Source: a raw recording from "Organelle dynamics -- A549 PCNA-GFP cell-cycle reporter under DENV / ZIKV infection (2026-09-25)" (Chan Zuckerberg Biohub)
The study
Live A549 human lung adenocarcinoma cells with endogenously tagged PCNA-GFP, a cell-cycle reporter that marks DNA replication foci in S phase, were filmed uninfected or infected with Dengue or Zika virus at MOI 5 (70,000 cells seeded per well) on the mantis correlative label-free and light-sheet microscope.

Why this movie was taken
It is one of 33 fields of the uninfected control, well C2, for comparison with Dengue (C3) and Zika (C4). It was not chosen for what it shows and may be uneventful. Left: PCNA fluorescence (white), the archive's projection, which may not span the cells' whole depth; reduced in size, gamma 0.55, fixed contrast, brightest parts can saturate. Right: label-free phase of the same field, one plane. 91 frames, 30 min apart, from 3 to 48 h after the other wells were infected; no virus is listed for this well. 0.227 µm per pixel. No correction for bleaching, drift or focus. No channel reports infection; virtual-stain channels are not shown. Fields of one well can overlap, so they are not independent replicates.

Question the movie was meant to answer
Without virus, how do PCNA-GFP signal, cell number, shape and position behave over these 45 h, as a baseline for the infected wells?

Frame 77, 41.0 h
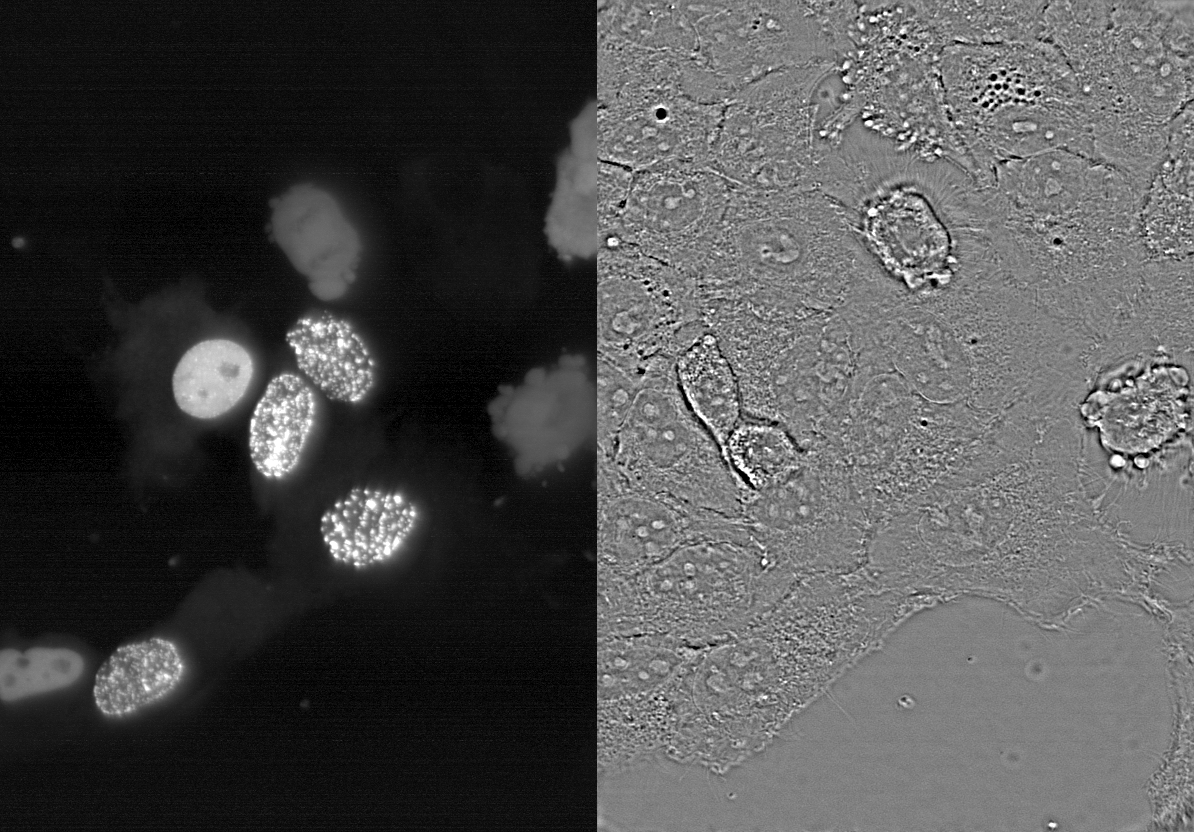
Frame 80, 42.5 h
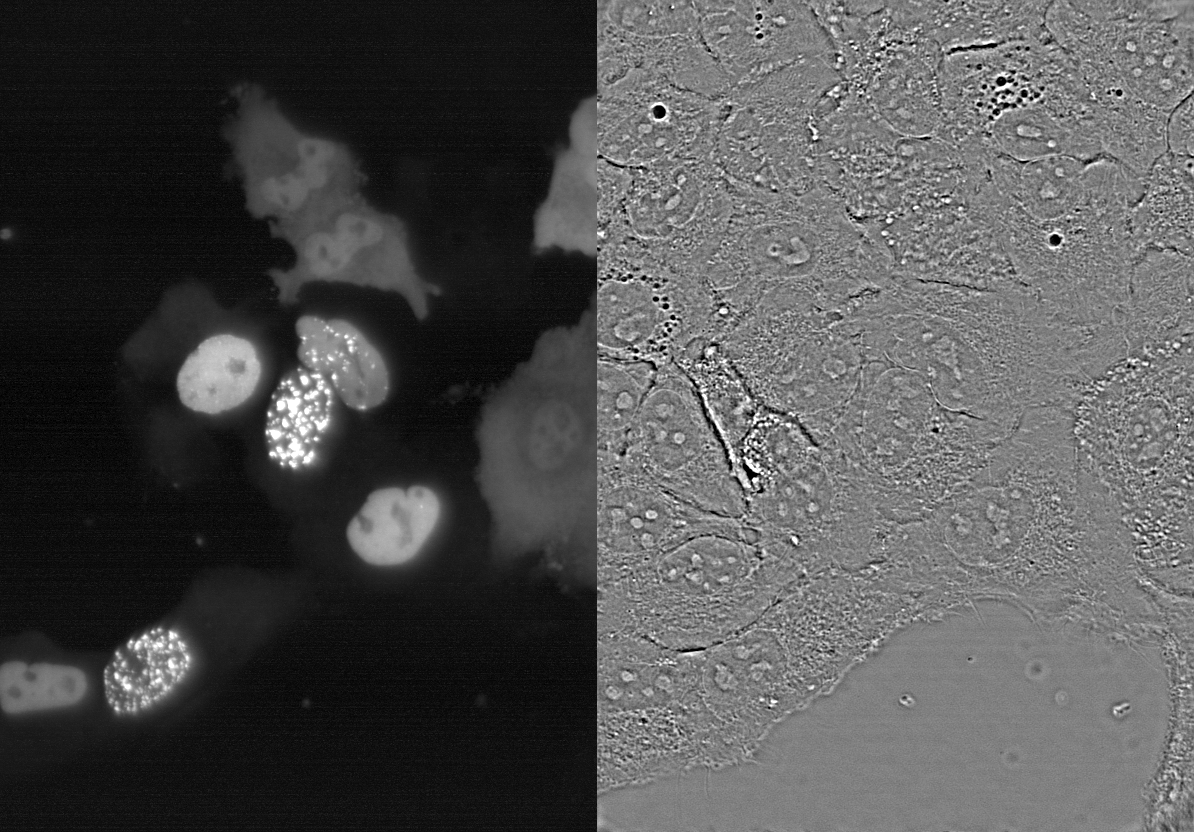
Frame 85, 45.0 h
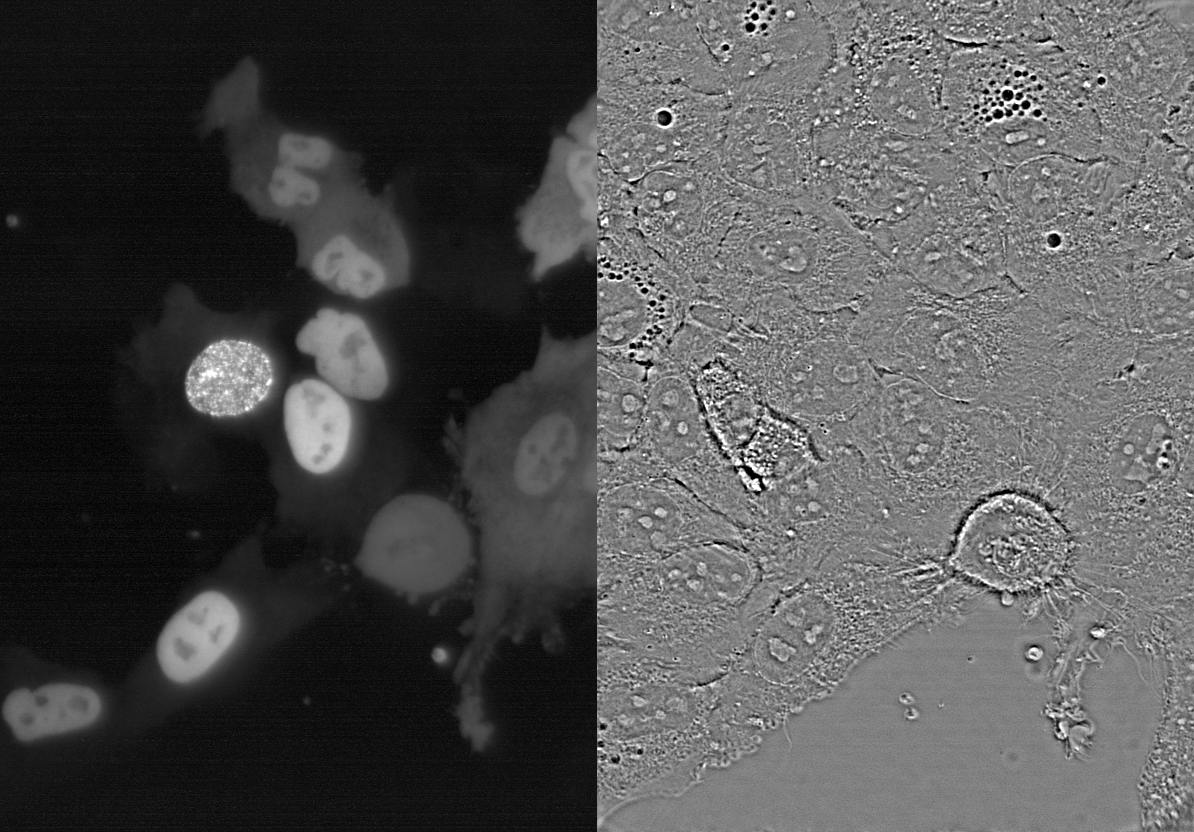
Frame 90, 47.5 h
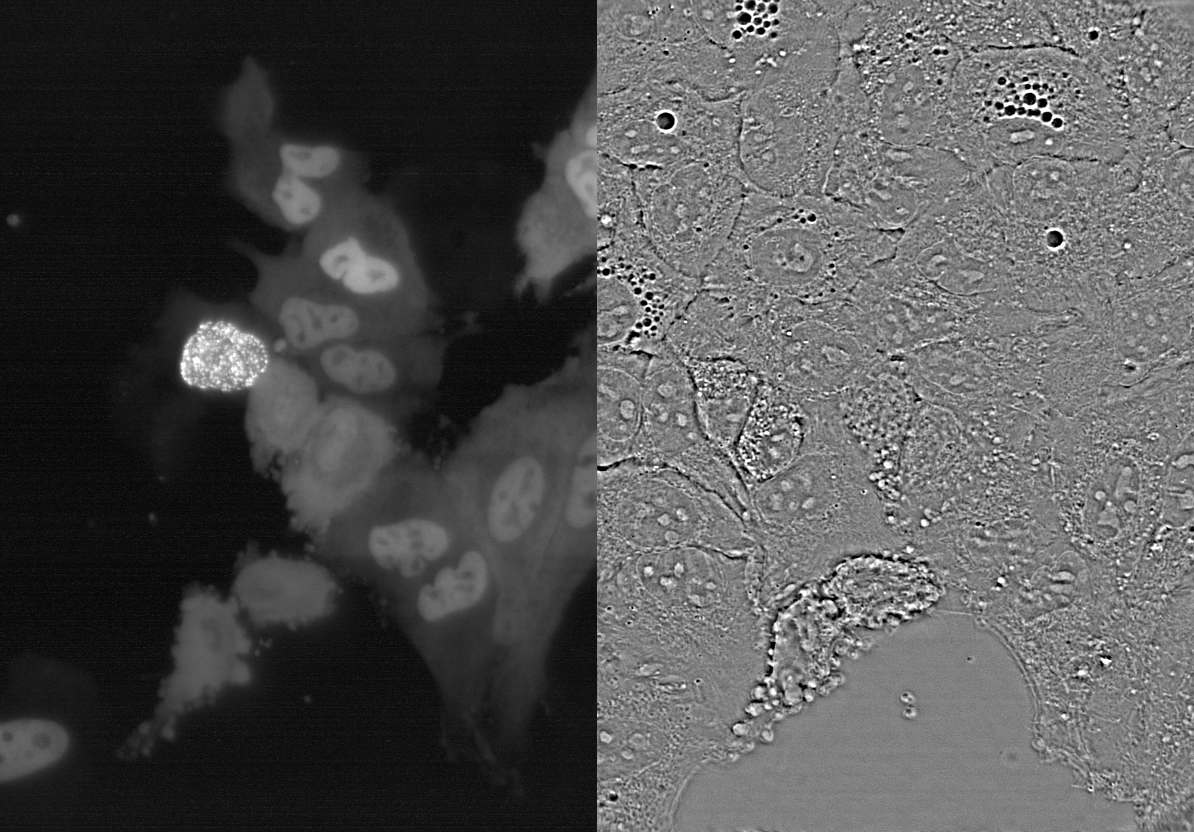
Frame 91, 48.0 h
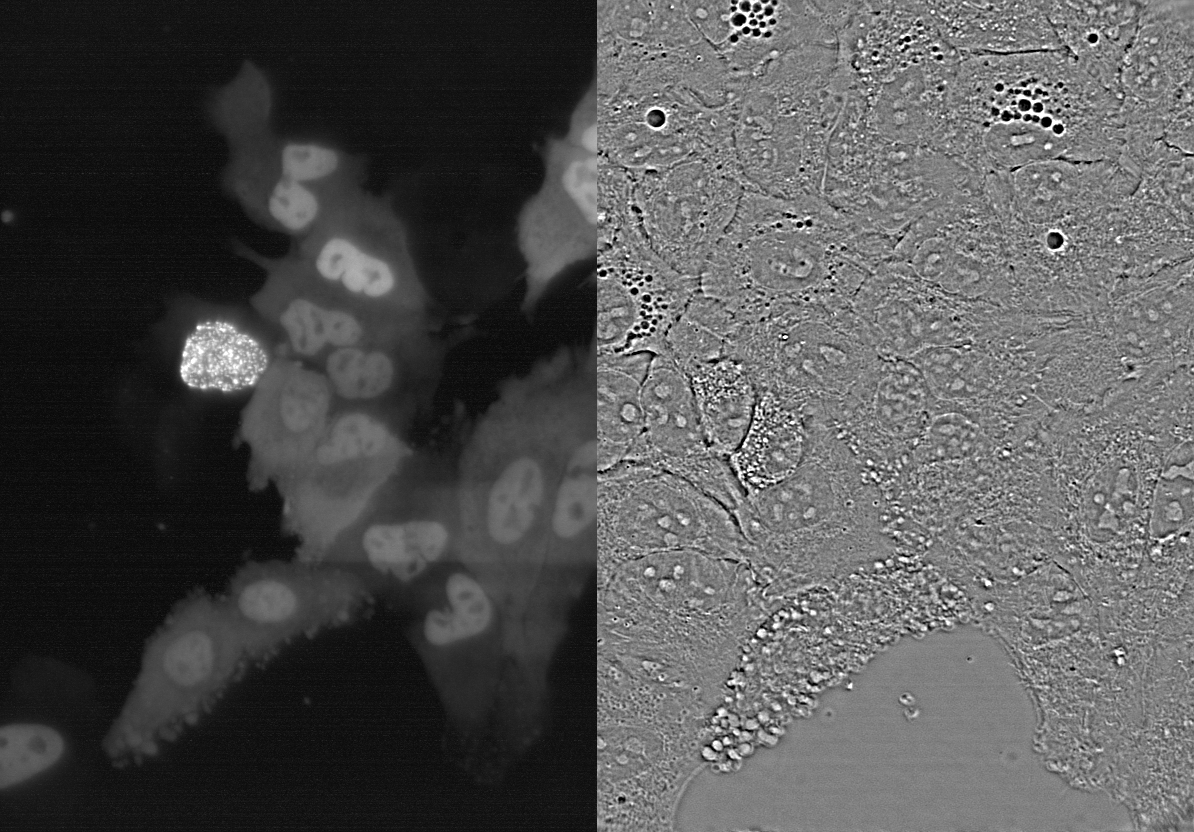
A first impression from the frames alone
A nucleus loses its replication foci for about 3 h, regains them without dividing, and holds them to the end. Seen: after about 10 h of foci, PCNA becomes nearly smooth with nucleolar gaps back by 40-40.5 h and no preceding large late clusters. Dense foci return at 43-43.5 h and persist to 48 h, while the probable sister builds coarse clusters, unloads and divides. Established: S phase normally ends through coarse late-replicating clusters, as the other followed nuclei here do. Inference: clamps were unloaded before late replication (a paused S phase that restarted), or licensing and firing recurred without mitosis (re-replication or endocycle entry). The return to the earlier fine pattern favours a pause. A reversible, nucleus-wide halt of this kind in an untreated cell is unusual.

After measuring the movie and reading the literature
A nucleus loses and regains DNA-copying spots
In one untreated lung cancer cell, the spots that mark DNA copying vanished across the nucleus before the usual late stage of copying, stayed away for about three hours, and came back without the cell dividing.

What cannot be tested comes first. This is one cell, with no label for DNA synthesis, DNA content or checkpoint activity, and the movie ends before it completes S phase. A focus loss and return is seen; a halt of synthesis and its cause are not.

PCNA gathers into foci while DNA is copied. Nuclei here normally show an early pattern, a fine mid-S pattern with a bright rim, coarse late clusters, a smooth G2 nucleus and then division. One round nucleus departs from this. Its foci appeared at 30.5 h and had reached the fine mid-S pattern by 39 h. Between 39.5 and 40.5 h texture fell from 0.106 to 0.054, the level of non-replicating nuclei, and bright spots fell from 31 to 10, then about 5. At 43.5 h foci returned and lasted to 48 h with no rounding or division.

The missing late stage is the strongest clue. Of 26 exits from S phase in five uninfected fields, 25 passed through high texture (0.143-0.208); only this one (0.107) did not. The fields share a well and may overlap. Foci came back directly as a mid-S pattern, not the early pattern seen at 30.5 h. This favours a pause within one S phase over a second S phase without mitosis.

A test of whether foci returned to the same sites did not settle the matter. Frames 74 and 82 correlate at 0.52. Other nuclei over the same 4 h have median 0.39 but reach 0.54 (60 pairs, 27 nuclei), and wrong-rotation nulls reach 0.55. My earlier narrower test overstated this. Nuclear area was flat in the gap, which is supportive only.

Could the data processing have produced it? The displayed image is a projection that may miss depth, with gamma and saturation. Residual foci outside the projected planes cannot be excluded without the raw stack. But saturation was absent in the gap, touching neighbours kept sharp foci, nucleolar edges stayed clear, and the fall in edge slope matches what neighbours show on entering G2. A 13% drop in summed signal at frames 77-78 is unexplained.

The event was flagged in 1 of 83 track fragments in six movies. Two Zika-field nuclei lost mid-S foci just before dying, so focus loss alone can also signal a sick cell.

Hydroxyurea causes reversible PCNA loss (PMC11765805), and spontaneous stress slows synthesis through ATR and CDK2 (PMC6436092). What I did not find is the spontaneous, hours-long form. Next: the raw stack at 40-43 h, all 33 control fields, then EdU and RPA reporters.

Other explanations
1. Re-replication or endocycle after S phase (about 15%). For: foci return without mitosis. Against: no coarse late stage before the gap, and direct return as a mid-S pattern. The site-memory test does not exclude it, and DNA content was not measured.
2. PCNA came off or was blocked while synthesis continued (about 10%). Cannot be tested here; flat area is only weak evidence against it.
3. Nuclear rupture (about 2%). Surrounding signal stays at 0.020-0.030. Against my reading: summed signal drops 13% between frames 77 and 78.
4. Focus or projection artefact (about 2%). Edge slope does fall in the gap, from about 15 to 10-13, but neighbours show the same fall on entering G2 in focus (about 16 to 6-9), and this nucleus in G1 was about 7. Touching neighbours keep sharp foci in the same frames.
5. Tracking swap (under 1%). Track, area and nucleolar landmarks are continuous.

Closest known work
Nearest: PMC11765805 (opened, checks, part of the text). Hydroxyurea rapidly removes PCNA foci in live HeLa (also PC3 and DU145); after washout, PCNA re-accumulates and HeLa cells finish S phase and divide. Same: reversible nucleus-wide PCNA loss in S phase. Differs: drug-induced, 1 h. Left as new: one untreated cell doing this alone for about 3 h while touching neighbours do not.
PMC6436092 (opened at keyword passages): in unperturbed MCF10A cells, ATR-triggered CDK2 dips slow global DNA synthesis. Differs: graded rate changes, no hours-long PCNA focus loss in the passages read.
PMC10338338 (opened at keyword passages): cells past the restriction point leave the cycle after losing mitogen or CDK4/6 activity. Differs: inhibitor-driven; no pause and restart in the passages read.
PMC5464964 and PMC3447815 (opened by keyword): endogenous PCNA reporters. Keywords returned only references and a hydroxyurea video legend, so not tested.
PMC12219636 (not opened, abstract only): ATR control in unperturbed S phase.

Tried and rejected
- Site memory: a narrow-rotation test seemed strong, but a fair comparison with 27 other nuclei put this pair at the top end, not outside. Withdrawn as key evidence.
- First segmentation used wrong seeds at frame 75; corrected.
- Possible repeats: low-texture exits were mid-S dips, truncated tracks or two dying Zika-field nuclei; one further automated hit was false.
- A change in nucleolar appearance in phase in frames 74-78 could not be separated from focus.
- The sister relation to the elongated nucleus was not verified.

